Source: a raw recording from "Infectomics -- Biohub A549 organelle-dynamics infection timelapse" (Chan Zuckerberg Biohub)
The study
The archive films live A549 human lung adenocarcinoma cells carrying fluorescent reporters, with and without flavivirus, by light-sheet fluorescence and label-free microscopy on the Mantis microscope. With this marker there are 45 Zika fields (MOI 5, five wells) and 9 uninfected control fields (one well).

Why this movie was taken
It is one field of many, from well B3, Zika virus at MOI 5, not chosen for what it shows and possibly uneventful. Left panel: fluorescence, green = SEC61B (endoplasmic reticulum), magenta = pAL17 (viral infection reporter). From general knowledge, not the record, such sensors are anchored in the endoplasmic reticulum and move into the nucleus once cut by the viral protease. Right panel: label-free phase of the same field, one plane. 57 frames, 30 min apart, 5 h to 33 h after infection (taking the archive's 'hours post perturbation' as the first frame); 0.260 µm per pixel. Frame 9 appears to be the one listed as empty and shown black. Fluorescence is a projection that may not span the whole cell depth, reduced in size, gamma 0.7, fixed contrast; the brightest parts can saturate. Bleaching, drift and focus are uncorrected. Fields of one well can overlap.

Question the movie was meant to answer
Do the distribution of the infection reporter, the endoplasmic reticulum and cell shape change over this period, and if so when and in which cells?

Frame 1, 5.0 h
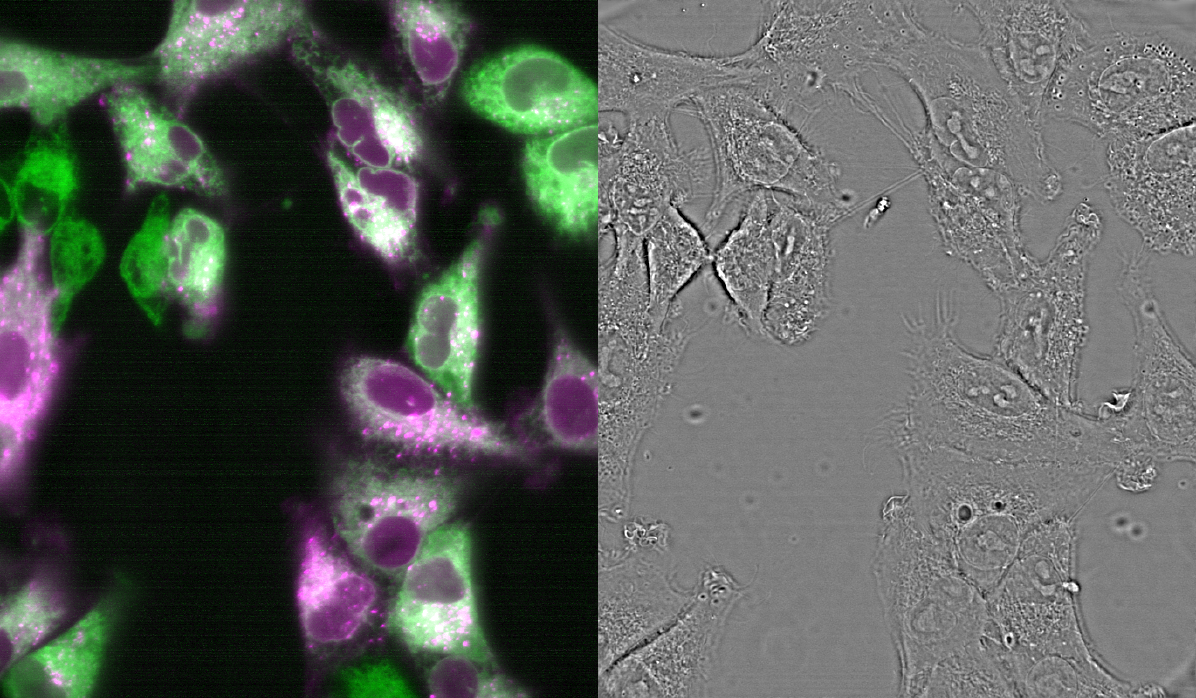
These A549 lung epithelial cells are about to show whether Zika virus takes over their endoplasmic reticulum (ER). SEC61B, a subunit of the ER channel that admits new proteins, marks the ER and the continuous nuclear envelope. In other work, flaviviruses translate their polyprotein at this membrane, cut it partly with the viral NS2B-NS3 protease, and fold the ER into replication compartments. The reporter is probably held at the ER until that protease releases its fluorescent part to enter the nucleus.

At 5 h the ER looks largely ordinary: SEC61B fills the cytoplasm, densest beside the nucleus, thins to a network at the edges and outlines smooth or lobed nuclei. The cells are spread and attached, with nucleoli visible in phase and fine fibres at some margins.

Reporter already fills several nuclei, notably the oval one at the centre of the cluster, while neighbours have paler nuclei and a few cells show almost none. This could be early cleavage, but 5 h is early for much protease, so uncleaved leak or uneven expression is at least as likely. Bright cytoplasmic reporter puncta may be lysosomes or aggregates. Nuclear signal alone therefore does not identify infected cells; each cell's change from this baseline will be more telling.

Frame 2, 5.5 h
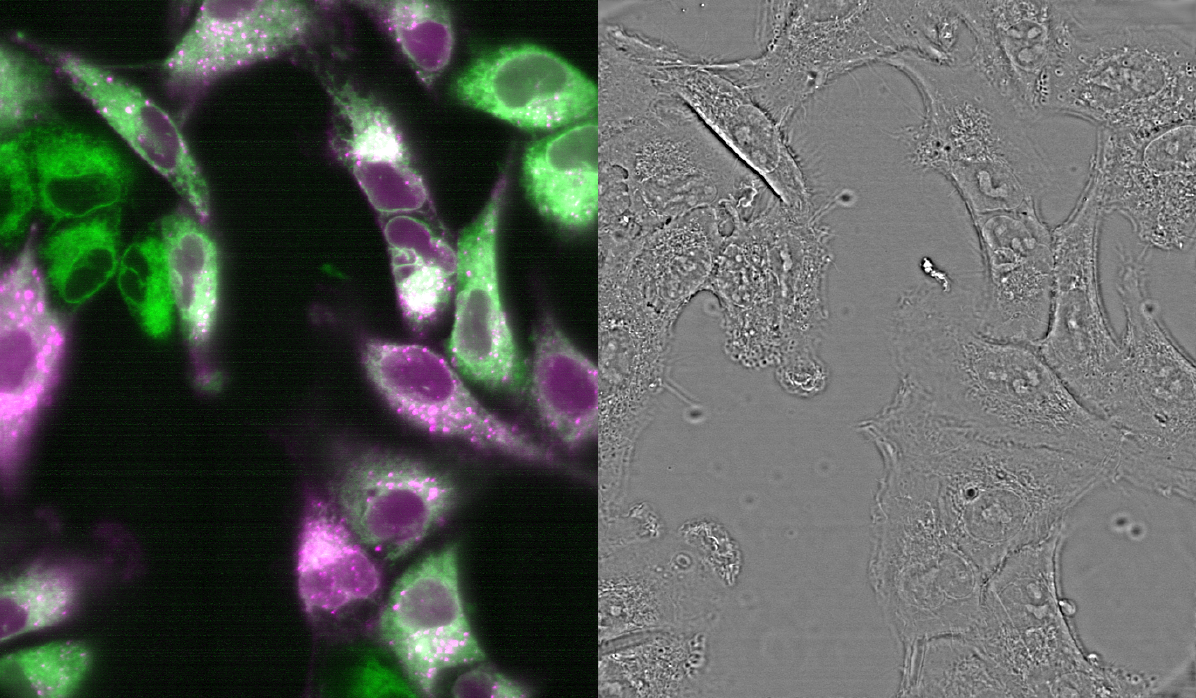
The cells are still moving and reshaping, with no clear sign that Zika is remodelling their ER. In the neighbouring pair with lobed nuclei, the upper cell's dense ER mass, which also holds much reporter, has moved from beside the nucleus to its far side. The two nuclei now face each other with the ER masses at opposite ends, probably because the cells are turning their centrosome-Golgi-ER axes apart as they migrate. Viral membrane accumulation could also thicken perinuclear ER, but these masses were already present at 5 h and have mainly been repositioned.

The upper nucleus and that of the cell to the right have lost their two-lobed outlines, so at least some lobing reflects reversible mechanical strain or viewing angle rather than fixed damage. The right-hand cell has elongated, and an upper-left cell has become a narrow spindle.

Nuclear reporter keeps its earlier ranking, strong in the central oval cell and pale in the elongated cell, giving no evidence of new protease cleavage.

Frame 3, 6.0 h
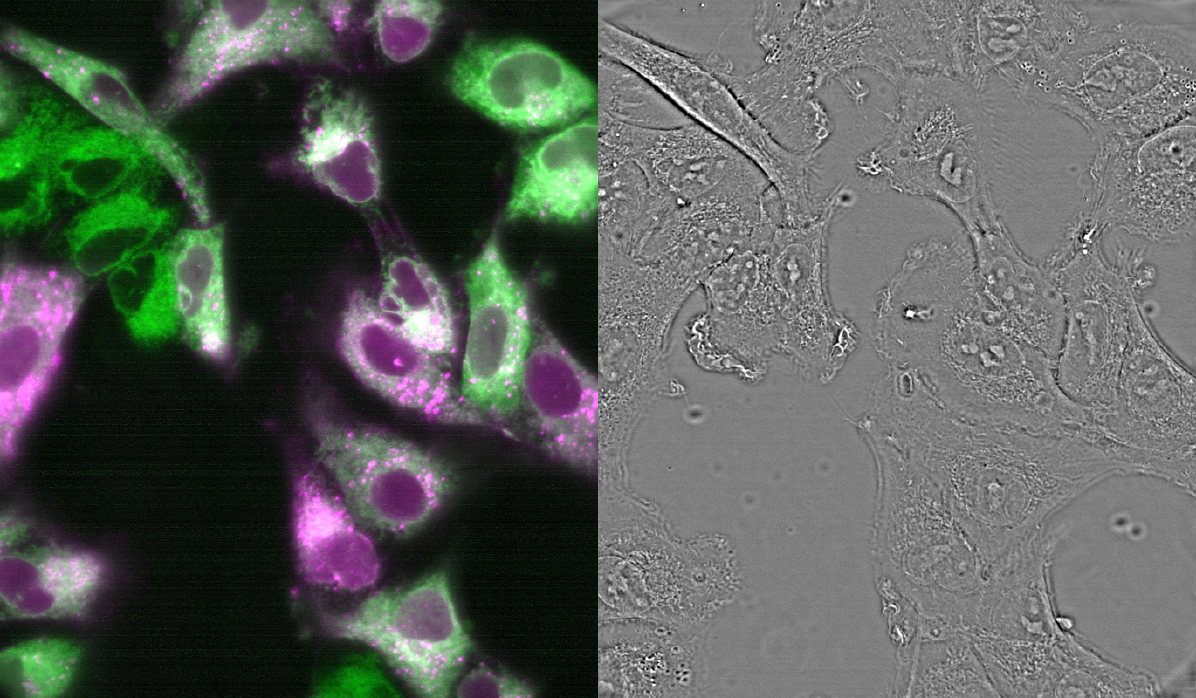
Migration is pulling the facing pair apart. Their nuclei, almost touching at 5.5 h, are now separated by a narrow cytoplasmic neck carrying fine strands of ER and reporter, while the dense ER masses stay at opposite ends. Matching reporter levels and mirror-image layout suggest they could be sister cells, but no division was seen; stretched adhesion between neighbours would look similar.

The upper nucleus is indented again beside its ER mass, fitting changing mechanical strain. In the lower cell, small SEC61B-rimmed compartments containing reporter persist beside the main nucleus, so these are more likely stable lobes or micronuclei than passing folds. They were present at 5 to 5.5 h and cannot be credited to Zika.

The central oval cell has shortened and now abuts or overlaps the lower partner, with a broad lamella in phase. The cell left of the gap has pulled in its trailing process. Nuclear reporter shows no convincing rise, so protease activity remains undetected.

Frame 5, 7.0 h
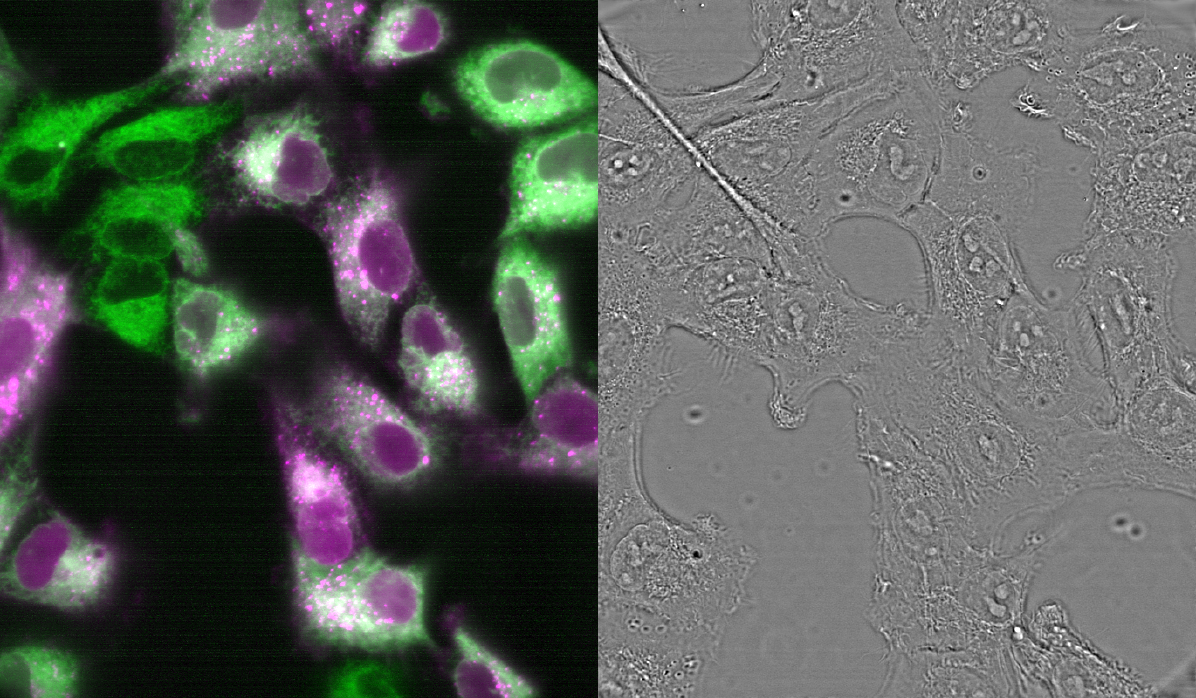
The oval cell has crawled past the lower partner and now sits between the former facing pair, moving more than one nuclear length in an hour. Its rear process toward the right-hand neighbours was pulled in first, and its reporter puncta, clustered in that rear at 6 h, now lie along one side of the nucleus. This looks like ordinary front-to-rear migration with organelles carried along, and the strands linking the pair are no longer distinguishable.

The lower partner's small SEC61B-rimmed compartments cannot now be resolved, which weakens my reading of stable micronuclei; merging lobes or rotation could explain it. Its dense ER has loosened into a broader, granular patch, probably as the cell relaxes or turns.

The upper-left spindle cell has moved mostly out of view, leaving a taut trailing process in phase, its tip probably holding the small ER patch. Neighbours' thin lamellae now enclose a rounded cell-free gap. Nuclear reporter still shows no convincing gain, so there remains no sign of protease cleavage.

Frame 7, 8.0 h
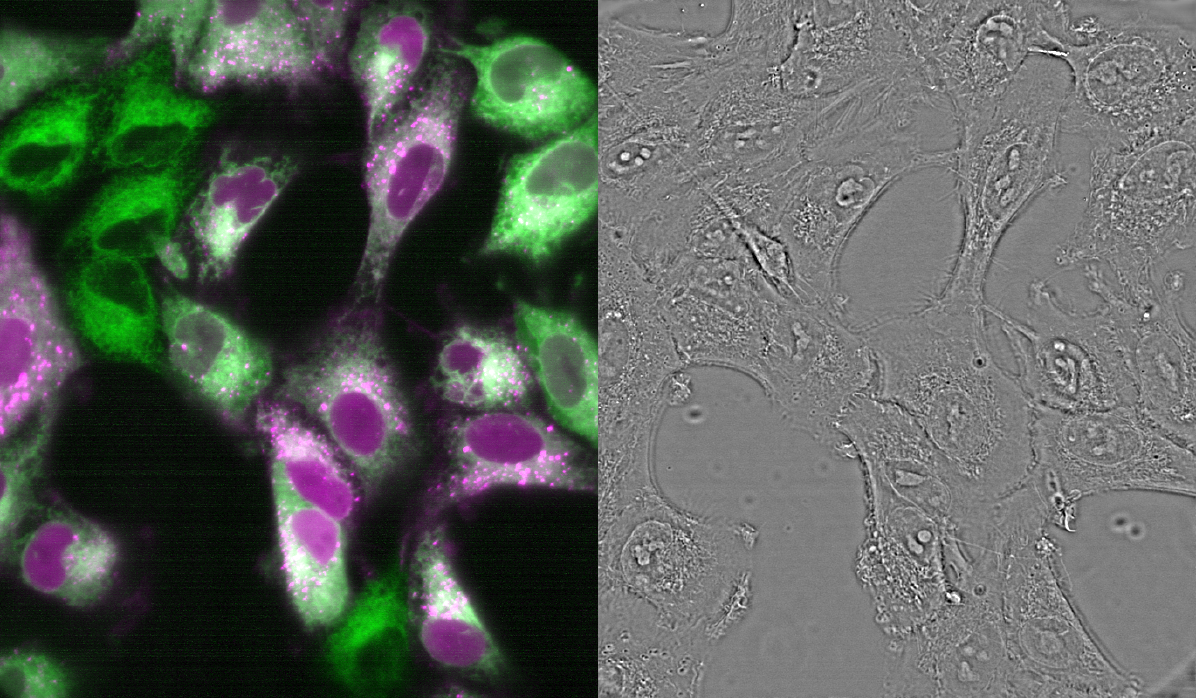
The cells remain in active migration, and the first trace of Zika protease activity may be appearing in their nuclei. Between 7 and 8 h nuclear reporter rises by about a fifth to two fifths in several non-dividing cells, while the oval cell and the lower partner barely change. ER reporter has not yet fallen, so thickness or focus could still contribute; in other work, dengue began driving a similar ER-anchored reporter into nuclei at about 8 h (PMC9640912). The oval cell has pulled away from the lower partner, advancing about a nuclear length while stretching a long rear process with thin ER at its tip. Its departure has enlarged the rounded cell-free gap.

The upper partner's nucleus first developed a SEC61B-lined cleft, then became multilobed. Such clefts are probably nuclear-envelope folds, perhaps caused by cytoskeletal force. The lower partner's small SEC61B-rimmed compartments reappeared at 7.5 h and are clearer now beside a small main nucleus, so I was too quick to weaken the case for persistent lobes or micronuclei at 7 h; rotation probably hid them. Neither change by itself implicates Zika.

The taut upper-left process shortened toward its inner tip into a small spindle, still with an ER patch but no visible nucleus. It may be a cytoplasmic fragment that broke from the departing cell rather than being pulled in behind it.

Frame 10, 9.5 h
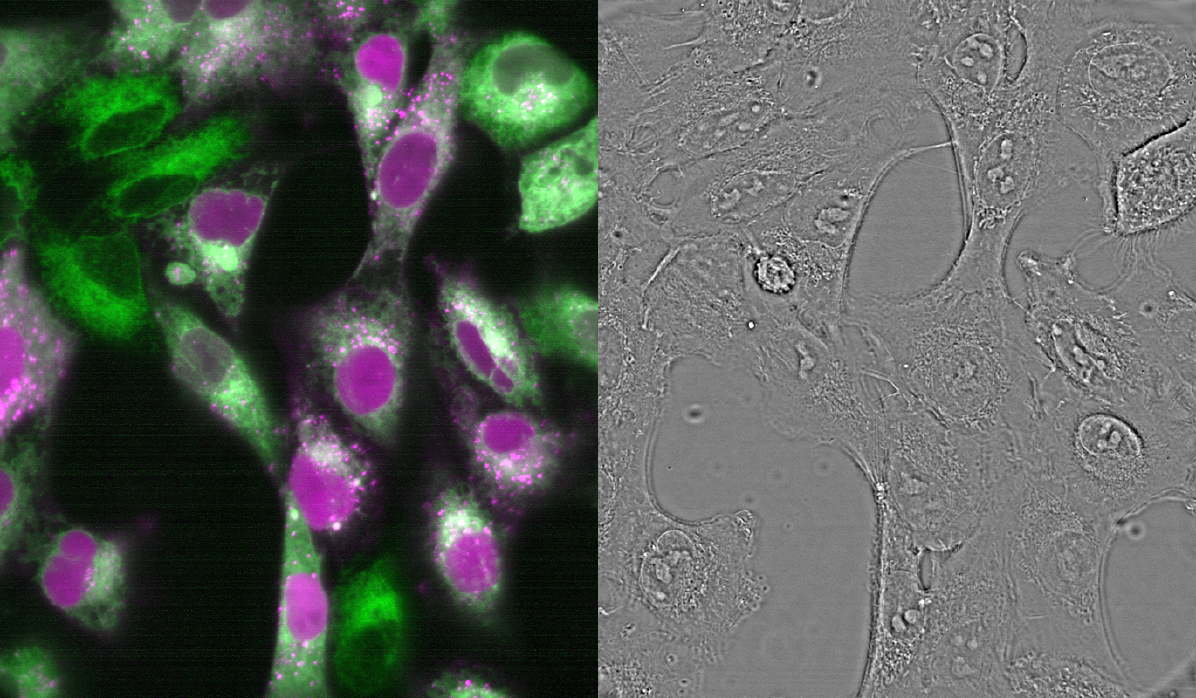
The cells are still migrating, but reporter is now leaving the ER for the nucleus, as expected if Zika protease is cutting it. Between 8 and 9.5 h nuclear reporter rises by about 25 to 75% in most tracked reporter-positive cells without division. In the round-nucleus cell at the centre of the column, the nucleus goes from about 0.6 to 1.1 times its perinuclear ER; a thicker cell would brighten both compartments instead. Weakly labelled nuclei stay pale, so cells are not in step.

In the cell beside the rounded gap and in one at the top of the column across it, the broad juxtanuclear ER has condensed into a compact, very bright SEC61B body. Zika membrane accumulation could do this, as could ER bunching during movement.

The gap-side nucleus lost its deep lobes by 8.5 h, so those folds were reversible. The partner's SEC61B-rimmed compartments instead persist as the cell elongates, favouring stable lobes or micronuclei.

The two cells with abutting nuclei have slid apart, the SEC61B-rich one stretching along the lower gap. At the right, one cell has contracted, leaving retraction fibres; this could precede division or detachment, but neither is visible. The small spindle has rounded into an ER-containing ball without a visible nucleus, supporting a shed cytoplasmic fragment.

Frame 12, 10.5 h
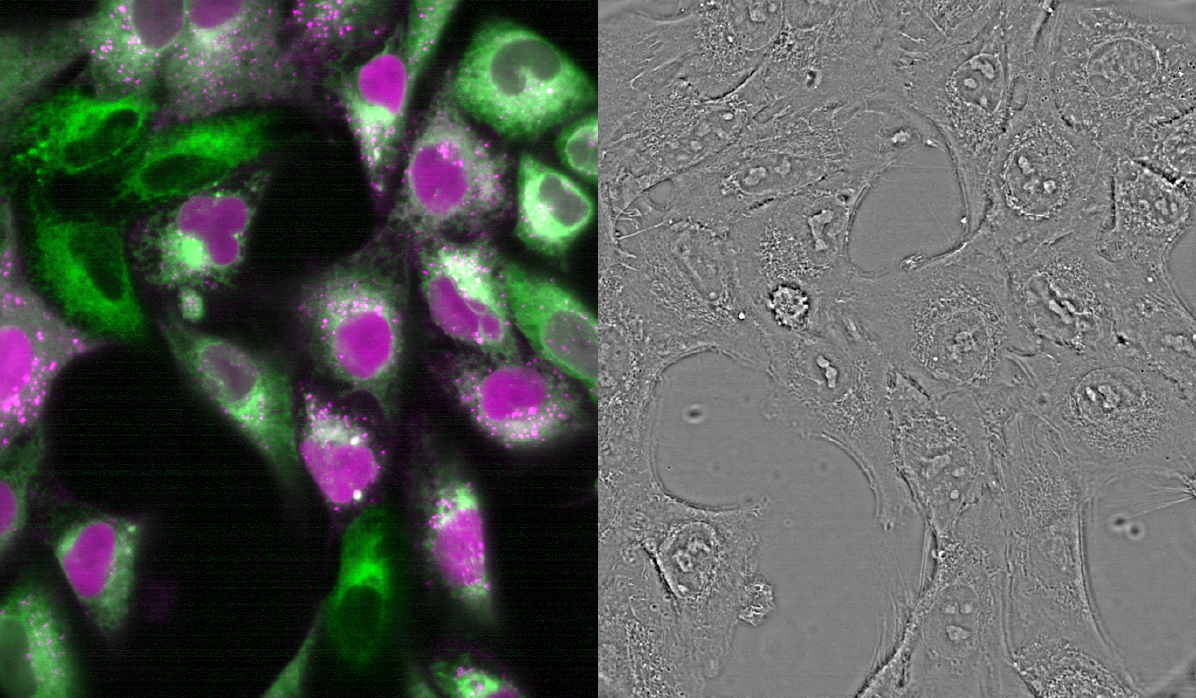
The cell that had contracted at the right has divided, so at least one cell in this Zika-exposed field can still complete mitosis. It rounded and pinched in the middle at 10 h, and now two neighbouring cells with dense SEC61B and similarly pale nuclei occupy its place, already flattening. Chromosome separation was not seen. Their pale nuclei suggest that nuclear-envelope breakdown alone did not load much reporter into the nucleus.

The gap-side nucleus has become deeply lobed again, its folds facing the dense ER body. This fits recurring local force, perhaps cytoskeletal around the centrosome. That ER body remains bright and compact, consistent with viral remodelling but not proof of it. The partner's small compartments persist as its nucleus broadens, further supporting lobes or micronuclei.

The cell on the lower gap has migrated out of view, and the rounded gap is narrowing. Non-dividing nuclei in the column gain roughly another tenth to fifth of reporter, reaching or exceeding the level in the ER beside them in several cells, so protease cleavage is probably continuing.

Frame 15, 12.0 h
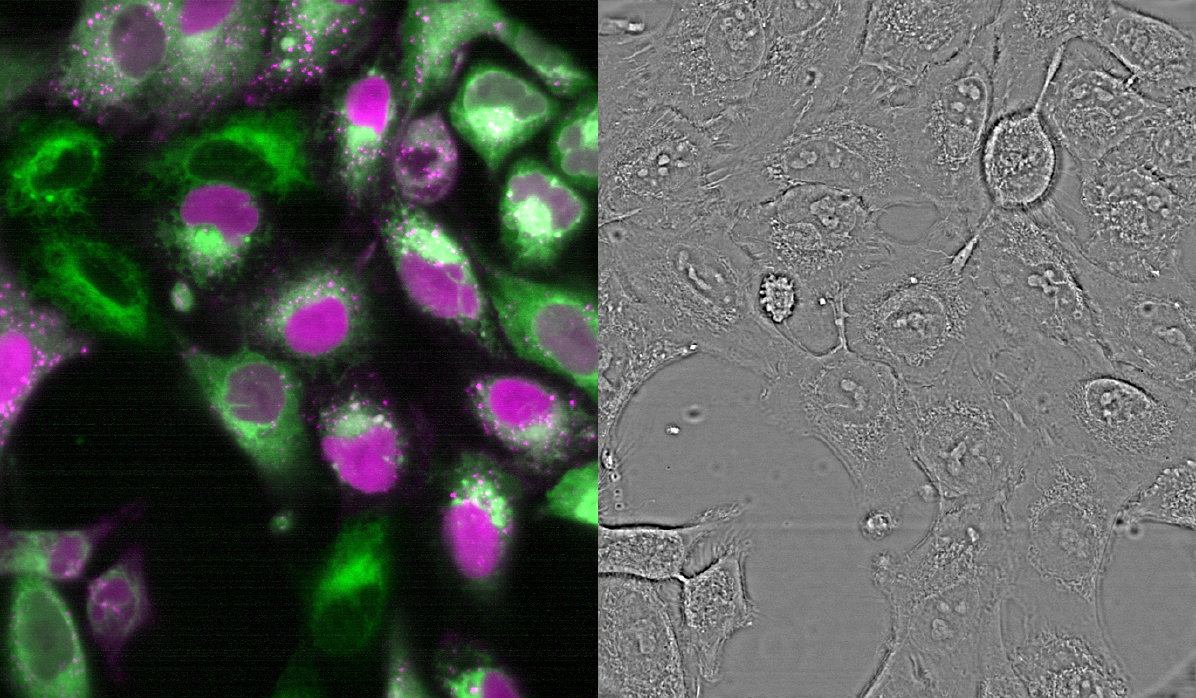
Division is now the most conspicuous event: two cells in this Zika-exposed field go through mitosis, and a third is entering it. At the upper right, the SEC61B-rich cell rounded and lost its nuclear outline at 11 h, then gave two flattening neighbours by 11.5 h. Their nuclei remain pale, supporting the earlier view that envelope breakdown alone does not load reporter.

The lower-left cell, with a reporter-filled nucleus at 11 h, rounded and spread that reporter through its cytoplasm by 11.5 h. At 12 h two joined, smaller cells carry it, partly regathered in their nuclei. The cell above the lobed-compartment partner is now rounded on retraction fibres, its reporter dispersed around a dark centre, probably condensed chromosomes excluding it. The nuclear reporter in these cells therefore behaves as a soluble pool, so mitosis, not just protease activity, can redistribute it.

Elsewhere the gap has almost closed and the gap-side nucleus has smoothed again. Non-dividing cells keep shifting reporter from ER to nucleus: in the round-nucleus cell of the column the ratio climbs from about 1.1 at 10.5 h to 1.6, and in the gap-side cell from about 0.7 at 10 h to 1.3. Mitosis cannot explain these gains, so protease cleavage remains the likelier cause.

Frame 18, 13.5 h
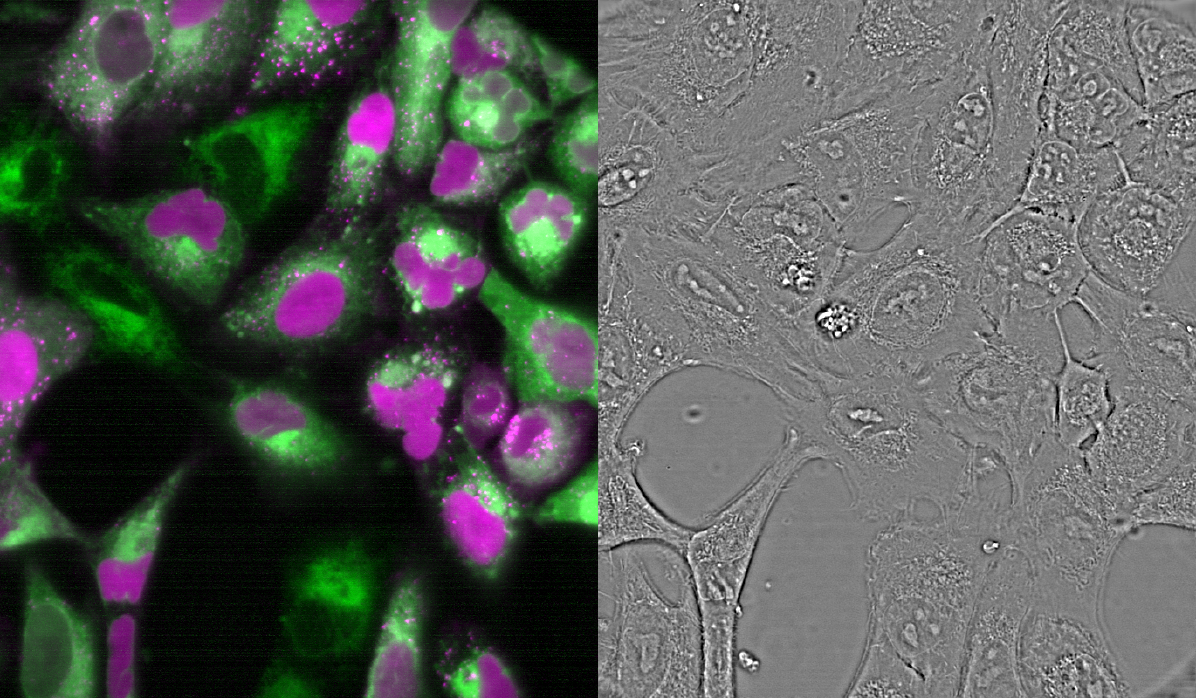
Recent daughters are rapidly reloading their nuclei with reporter, while several non-dividing nuclei deform around their ER. The rounded cell above the lobed-compartment partner divided by 12.5 h, and by 13 h both daughters' nuclei had filled again. This probably reflects active import of a soluble pool once the envelope reseals, so it need not mean new protease cleavage. The reporter-rich cell at the lower right repeated the sequence, releasing its reporter by 13 h and forming two joined daughters by 13.5 h, their nuclei only partly refilled.

The partner's nucleus progressed to a deeply lobed flower around a compact SEC61B mass, favouring lobes over my earlier micronuclei. The cell below it extruded a nuclear bulge, and the cells to its right and upper right, daughters of the 10 to 11.5 h divisions, are also lobed around dense ER. In other work, Zika gathers the ER into large perinuclear replication compartments (PMC10754076), so this could be infection, though migration force remains possible.

In non-dividing cells nuclear brightness has levelled off, but the ER keeps losing reporter, so nuclei now hold about 1.6 to 2.4 times the perinuclear level in several. That fits continued emptying of an ER-anchored pool by the protease.

